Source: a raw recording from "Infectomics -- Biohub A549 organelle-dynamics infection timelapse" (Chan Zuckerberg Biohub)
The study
The archive films live A549 human lung adenocarcinoma cells carrying fluorescent reporters, uninfected or infected with a flavivirus, by light-sheet fluorescence and label-free imaging. With this marker there are 45 fields given dengue virus and 9 uninfected control fields.

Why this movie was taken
It is one of many fields collected to follow cell organization during infection; it was not chosen for what it shows. Cells received dengue virus at MOI 5. Left panel: green is G3BP1, a cytosolic protein that gathers in stress granules; magenta is pAL40, a viral infection reporter. The record does not describe its design; from general knowledge, such sensors are anchored in the endoplasmic reticulum and move into the nucleus once cut by the viral protease. Right panel: label-free phase of the same field, one plane. There are 67 frames, 30 min apart, from 5 to 38 h after infection (taking the archive's 'hours post perturbation' as the first frame); 0.227 µm per pixel. Fluorescence is a projection that may not span the cells' whole depth, at gamma 0.7 and fixed contrast; the brightest parts can saturate. Bleaching, drift and focus are uncorrected.

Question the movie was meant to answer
Do the distributions of G3BP1 and the infection reporter, and the cells' shape and number, change over this period, and if so when and in which cells?

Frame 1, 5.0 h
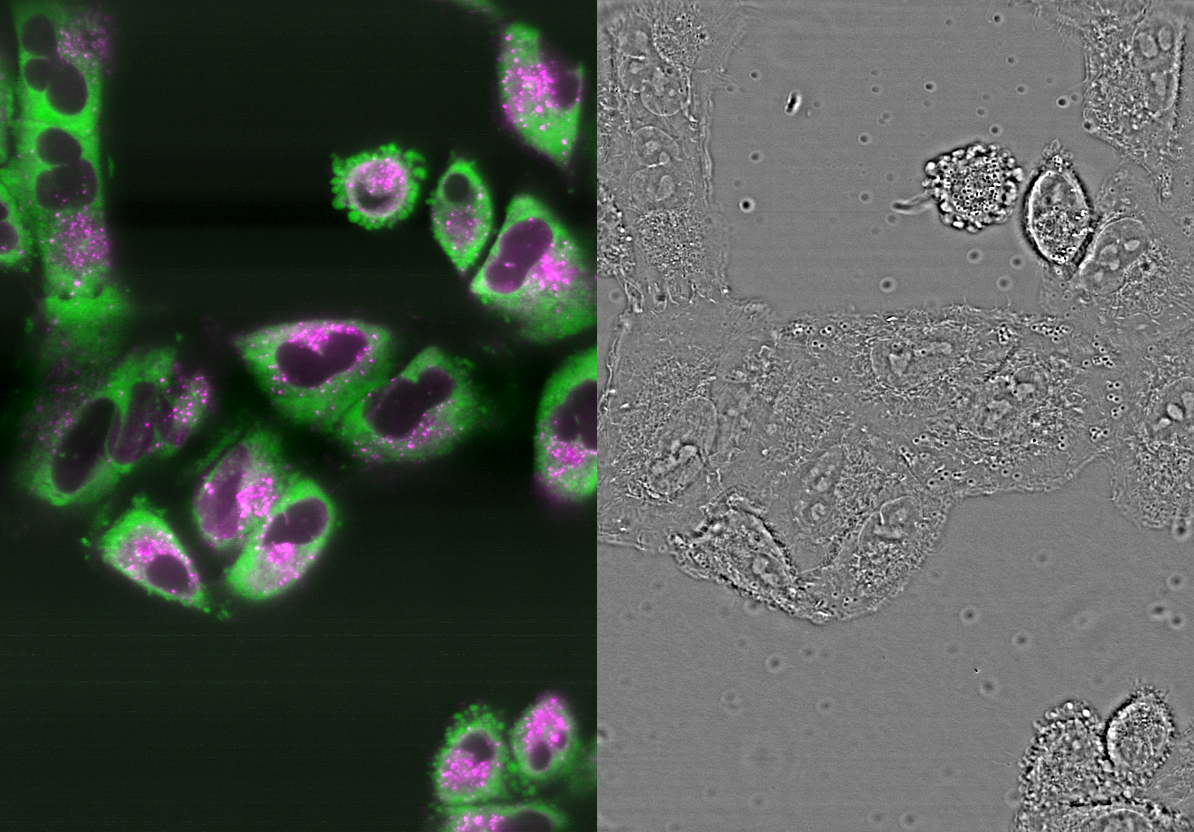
These A549 lung epithelial cells grow as a loose, flat island with open ground around it, and dengue virus was added 5 h ago. In other work, dengue enters by endocytosis, its RNA is translated at the ER, and the viral protease NS2B-3 cuts the polyprotein while the ER is remodelled into replication sites. Double-stranded RNA can activate PKR, stall translation and drive G3BP1 to condense with untranslated mRNA into stress granules, although flaviviruses often suppress this. The movie can therefore ask whether G3BP1 condenses and whether protease activity sends the reporter into the nucleus.

For now the cells look like hosts before strong viral protein production. G3BP1 is spread smoothly through the cytoplasm and excluded from the nuclei, with no clear stress granules. The reporter sits mostly in puncta clustered beside the nuclei, more like vesicles, perhaps lysosomes holding turned-over reporter, than a continuous ER network. Nuclei are mostly dark; one in the central cluster carries a faint haze, too weak to call cleavage without later frames.

Most cells are well spread, with distinct nucleoli in phase. One is rounded and covered in G3BP1-filled blebs, and a few others are compact with knobbly edges; this early, death, division or poor attachment are as likely as viral damage.

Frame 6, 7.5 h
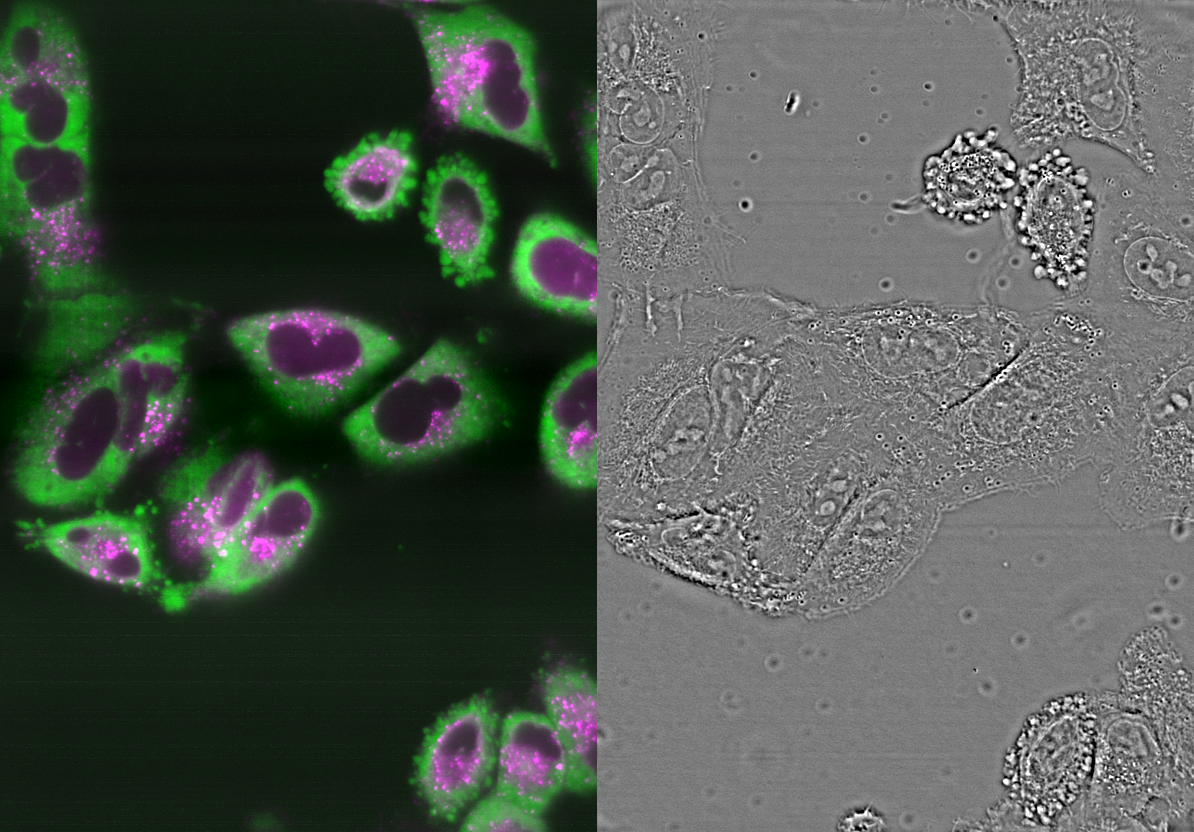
The cells are still moving and changing shape, with no sign yet of a stress response: G3BP1 stays smooth in the cytoplasm and forms no clear granules, so translation has probably not been shut down enough to trigger them.

Blebbing now looks more like cortical contractility in loosely attached cells than death. The compact cell beside the rounded one was smooth until 5.5 h, was covered in G3BP1-filled blebs by 6.0 h and stays so, while the rounded cell has blebbed for 2.5 h without breaking up. The cell at the island's lower edge rounds up and blebs around 6.0 h, then stretches out again, and one cell of the lower pair flattens. Actomyosin pressure probably pushes membrane off the cortex, and such recovery is unlike apoptosis.

The reporter remains mostly in perinuclear puncta, but the nucleus of the spread cell beside the blebbing pair gains a diffuse haze from about 6.0 h, while a central neighbour's stays dark. This could be early protease cleavage, or a change in that cell's depth as it moves.

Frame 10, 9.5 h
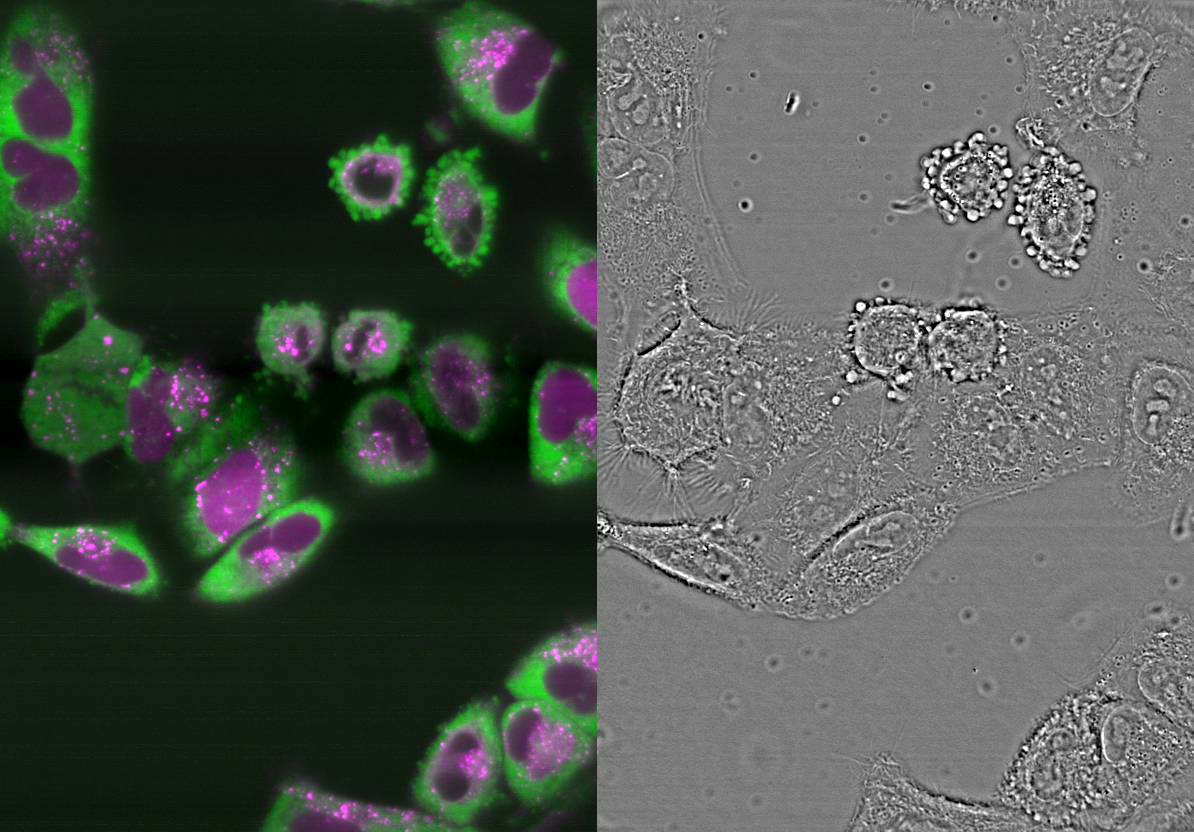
The cells are still cycling, so infection has not stopped division. In the central cluster, the right of two neighbours rounds up by 8.0 h, held by retraction fibres, and G3BP1 fills the former nuclear space as the envelope breaks down. Two blebbing daughters are present by 8.5 h and have re-formed nuclei that exclude G3BP1 by 9.0 h. Its left neighbour repeats this, rounded at 9.0 h and two daughters at 9.5 h. A third cell at the cluster's left edge has lost its nuclear exclusion and is drawing in, probably entering mitosis. The first daughters' blebs fade within half an hour, as expected of cytokinesis; the upper pair's blebs persist, so they need another cause.

The reporter's nuclear haze strengthens in the spread cell of the lower pair and a right-edge cell. Sustained gain supports early protease cleavage, but fainter rises elsewhere leave increased reporter expression or a depth change possible. G3BP1 still forms no clear granules.

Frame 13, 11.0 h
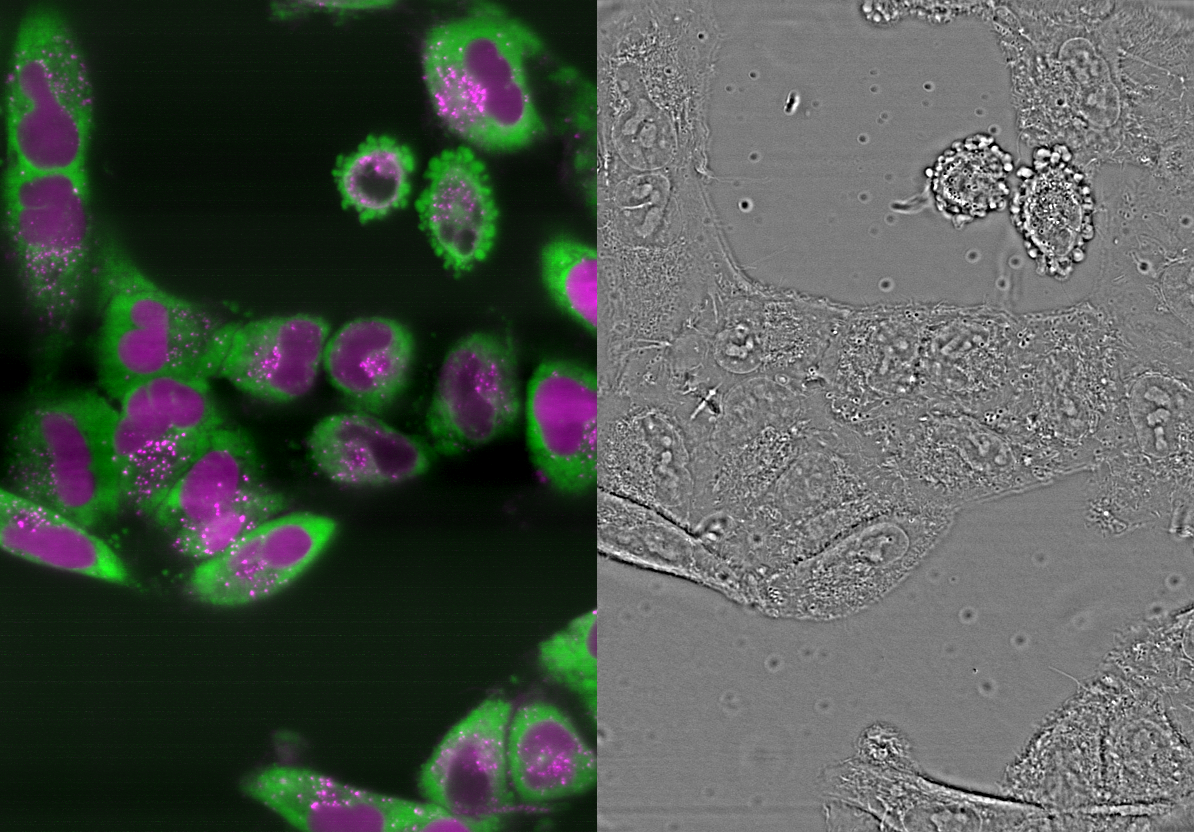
Division finishes in the cluster, and the daughters rebuild their nuclei and spread. The left-edge cell was indeed in mitosis: G3BP1 fills it at 9.5 h, and by 10.0 h it has become two cells whose nuclei exclude G3BP1. One daughter then flattens against the left column of cells, where their free edges meet in a smooth concave arc, probably held under actomyosin tension. The daughters from the preceding division lose their blebs by 10.0 h and also flatten.

The reporter's haze appears in these new nuclei within about half an hour of division and strengthens by 11.0 h. Nuclear signal now rises in most cells at differing levels: the median nucleus is about three times brighter than the cytoplasm around it, against about equal at 9.5 h. In four uninfected fields (all from one well) that ratio stays near 0.9 at this time, although cells there also express the reporter. So the rise accompanies infection and fits protease cleavage; in other work an ER-anchored sensor of this kind began entering nuclei about 8 h after dengue infection (PMC9640912). Cleavage itself is not measured here. The blebbing rounded cell's nucleus stays largely dark, so its blebbing does not track nuclear reporter. G3BP1 remains smooth, with no clear stress granules.

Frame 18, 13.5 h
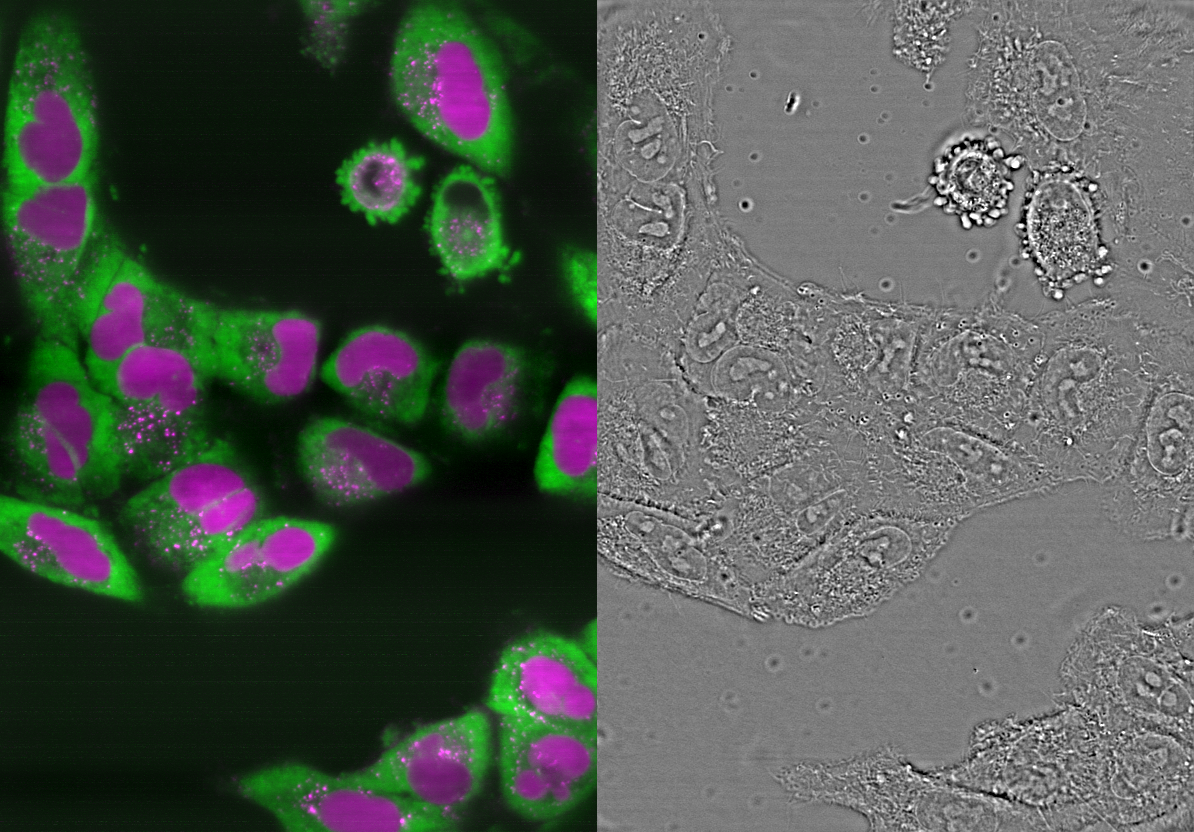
The nuclear reporter pool keeps growing while the cells remain otherwise healthy. The four cells along the island's central bridge, the cell below them and the spread upper-right cell all gain nuclear signal, at different levels; the median nucleus is now about 4.5 times brighter than its surroundings. In the upper-right cell and several bridge cells, the perinuclear puncta dim over the same period. A shift of reporter from a membrane pool into the nucleus would fit protease cleavage. Nuclei in four uninfected fields stay no brighter than their cytoplasm, so simple growth of expression or leaky import is a poor explanation, though puncta turnover may contribute to the dimming.

Many nuclei are bent around the punctate region, probably shaped by crowding and by cytoskeleton around the centrosome. By 13.5 h sharp clefts cross two nuclei, which could be envelope folds or overlapping nuclei.

Blebbing remains reversible: the right cell of the upper pair is smooth at 11.5 and 12.0 h, then blebs again from 12.5 h. A lower-right cell blebs around 12.0–12.5 h and has largely smoothed by 13.5 h. This favours episodic cortical contraction over death. G3BP1 stays diffuse, without clear stress granules, and no new division is evident.

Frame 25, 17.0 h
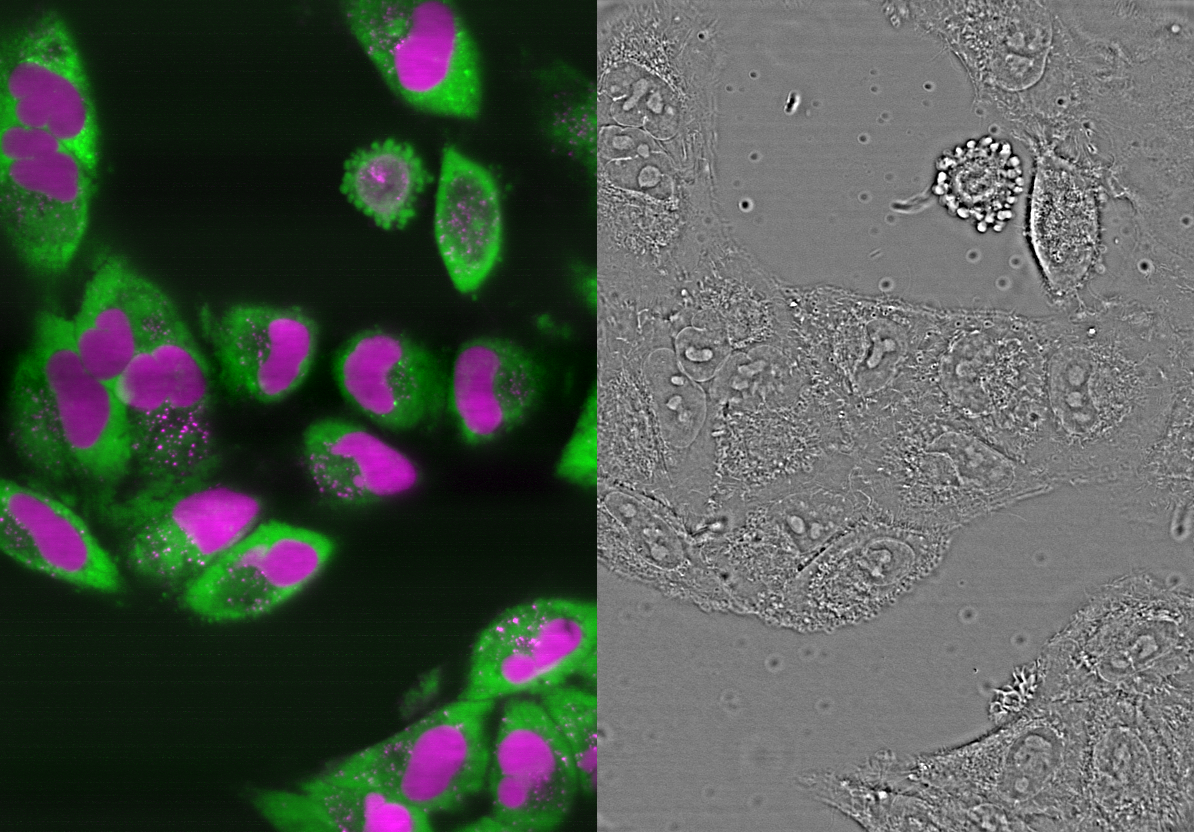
The first brief stress responses pass through single cells. In the left column's upper cell, G3BP1 is smooth at 14.5 h, then gathers at 15.0 h into small foci and bright clumps around the nucleus; these merge or thin to one or two large droplets by 16.0 h and loosen into a granular patch by 17.0 h. The middle bridge cell follows: diffuse at 15.5 h, it holds many bright cytoplasmic foci at 16.0 h and only a few small ones, mostly near its nuclear hollow, at 17.0 h. These are the first good candidates for stress granules, which form when stalled translation releases mRNA and dissolve as it recovers. PKR sensing of viral RNA could be the trigger, but nothing here tests that, and in hepatoma cells dengue activates PKR without raising eIF2α phosphorylation or forming granules (PMC5225315). Both nuclei already carried reporter, yet equally bright neighbours stay smooth, so nuclear reporter alone does not predict condensation.

Nuclear reporter still climbs in the right-hand bridge cell and in the cell below the bridge. At the lower-right cluster's lower border, a rounded cell with evenly mixed signals at 15.5 h is followed by a compact reporter-bright nucleus at 16.5 h, probably a division. The upper pair's right cell, with little nuclear reporter, loses most blebs by 14.0 h and becomes a smooth spindle, while its rounded neighbour keeps blebbing. The two nuclear clefts seen at 13.5 h are gone by 17.0 h, favouring reversible folds, though a fold in the left column's lower nucleus persists.

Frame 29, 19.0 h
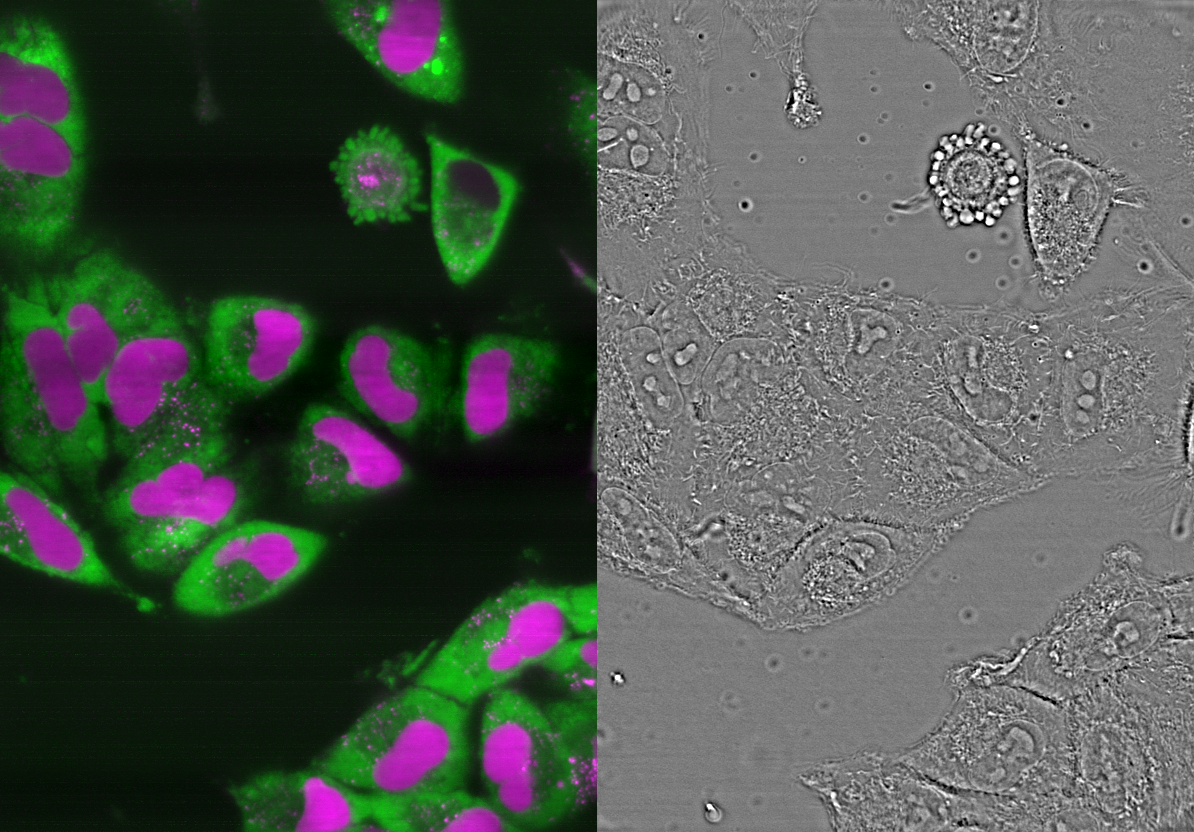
Another, longer-lasting stress response appears to begin in the spread upper-right cell. G3BP1 gathers into a few bright cytoplasmic foci from about 17.5–18.0 h, and by 19.0 h these are larger and lie on both sides of the nucleus. Their growth suggests condensation and possibly fusion of stress granules under stalled translation, perhaps through PKR, though an inclusion of overexpressed G3BP1 is also possible. The cell beside the lower-edge cell also starts to gather G3BP1, as a granular patch among its perinuclear reporter puncta from about 18.5 h. In the middle bridge cell, small foci linger in the nuclear hollow to about 18.5 h and are gone by 19.0 h, while the left column's upper cell has lost its discrete foci.

The right cell of the upper pair blebs again at 17.5 h, then spreads and by 19.0 h shows a large nucleus excluding G3BP1 and holding little reporter. Its dark nucleus is therefore not simply hidden by rounding; weak reporter expression or little cleavage remain possible.

Elsewhere nuclear reporter largely holds steady. The cell beside the lower-edge cell gains a lobed nucleus, and a lower-right cell extends and ruffles into open ground, so motility persists.

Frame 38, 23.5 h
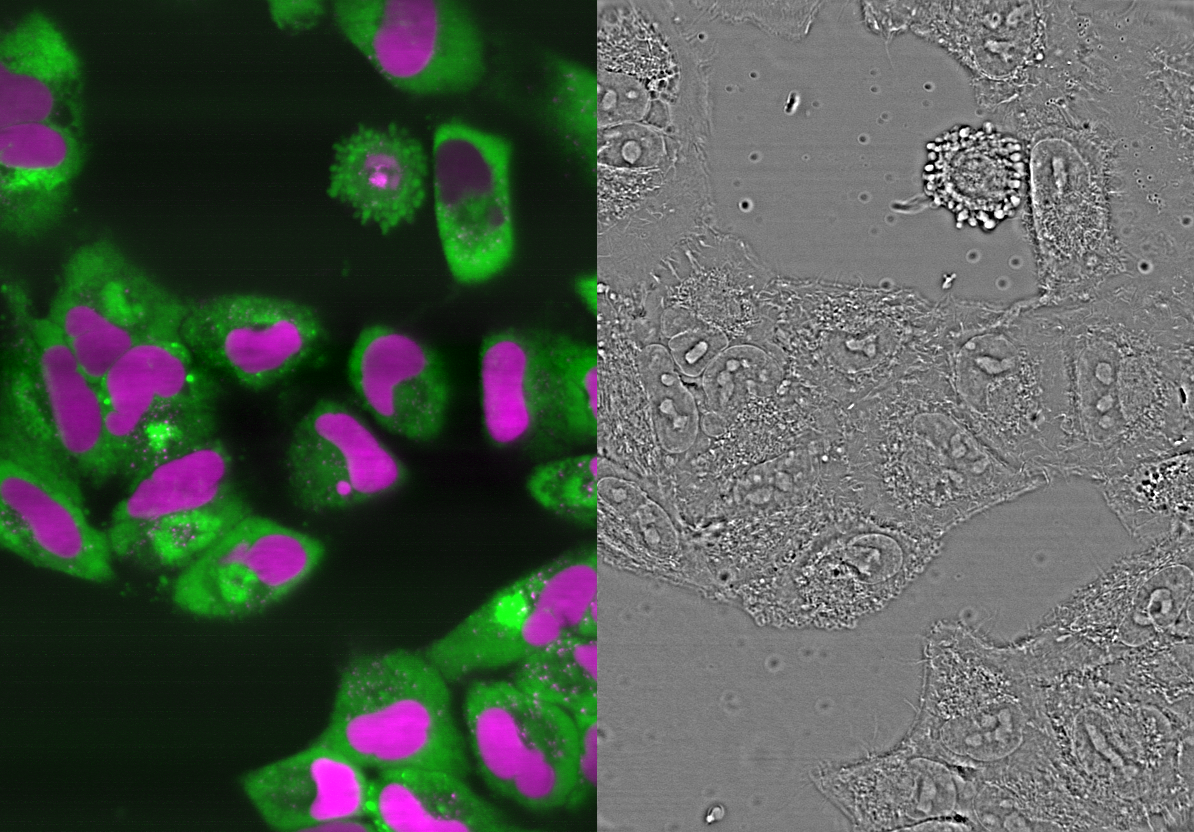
G3BP1 condensation is spreading to more cells and now takes different forms. In the upper cell of the lower-right cluster, scattered cytoplasmic foci at 20.0 h give way to one bright mass beside the nucleus by 21.0 h, which then enlarges and persists. Stress granules can fuse as they travel along microtubules toward the centrosome, but an aggresome-like inclusion is also possible. In the cell beside the lower-edge cell, the patch brightens around 20.5 h and opens into a looser ring around reporter puncta by 21.0–21.5 h, and the lower-edge cell follows from 22.0 h, in its nuclear hollow. These could instead be G3BP1 gathered around remodelled perinuclear membranes. The left cluster joins at 22.0–23.0 h: its uppermost cell forms a ring at 22.0 h that becomes a bright patch by 22.5–23.0 h and fades by 23.5 h, while its lower neighbours gain scattered foci at 22.5 h and then a compact patch. The left column's lower cell gains a patch at about the same time. Uninfected fields show no comparable foci at these times.

The upper-right cell's granules shrink and vanish by about 23.0 h, which argues against the permanent inclusion I considered.

Nuclear reporter stays strong. One bridge nucleus pushes out a small reporter-filled body, distinct by 22.0 h, probably a nuclear bud or micronucleus, while the lobed nucleus beside the lower-edge cell smooths by 21.0 h.

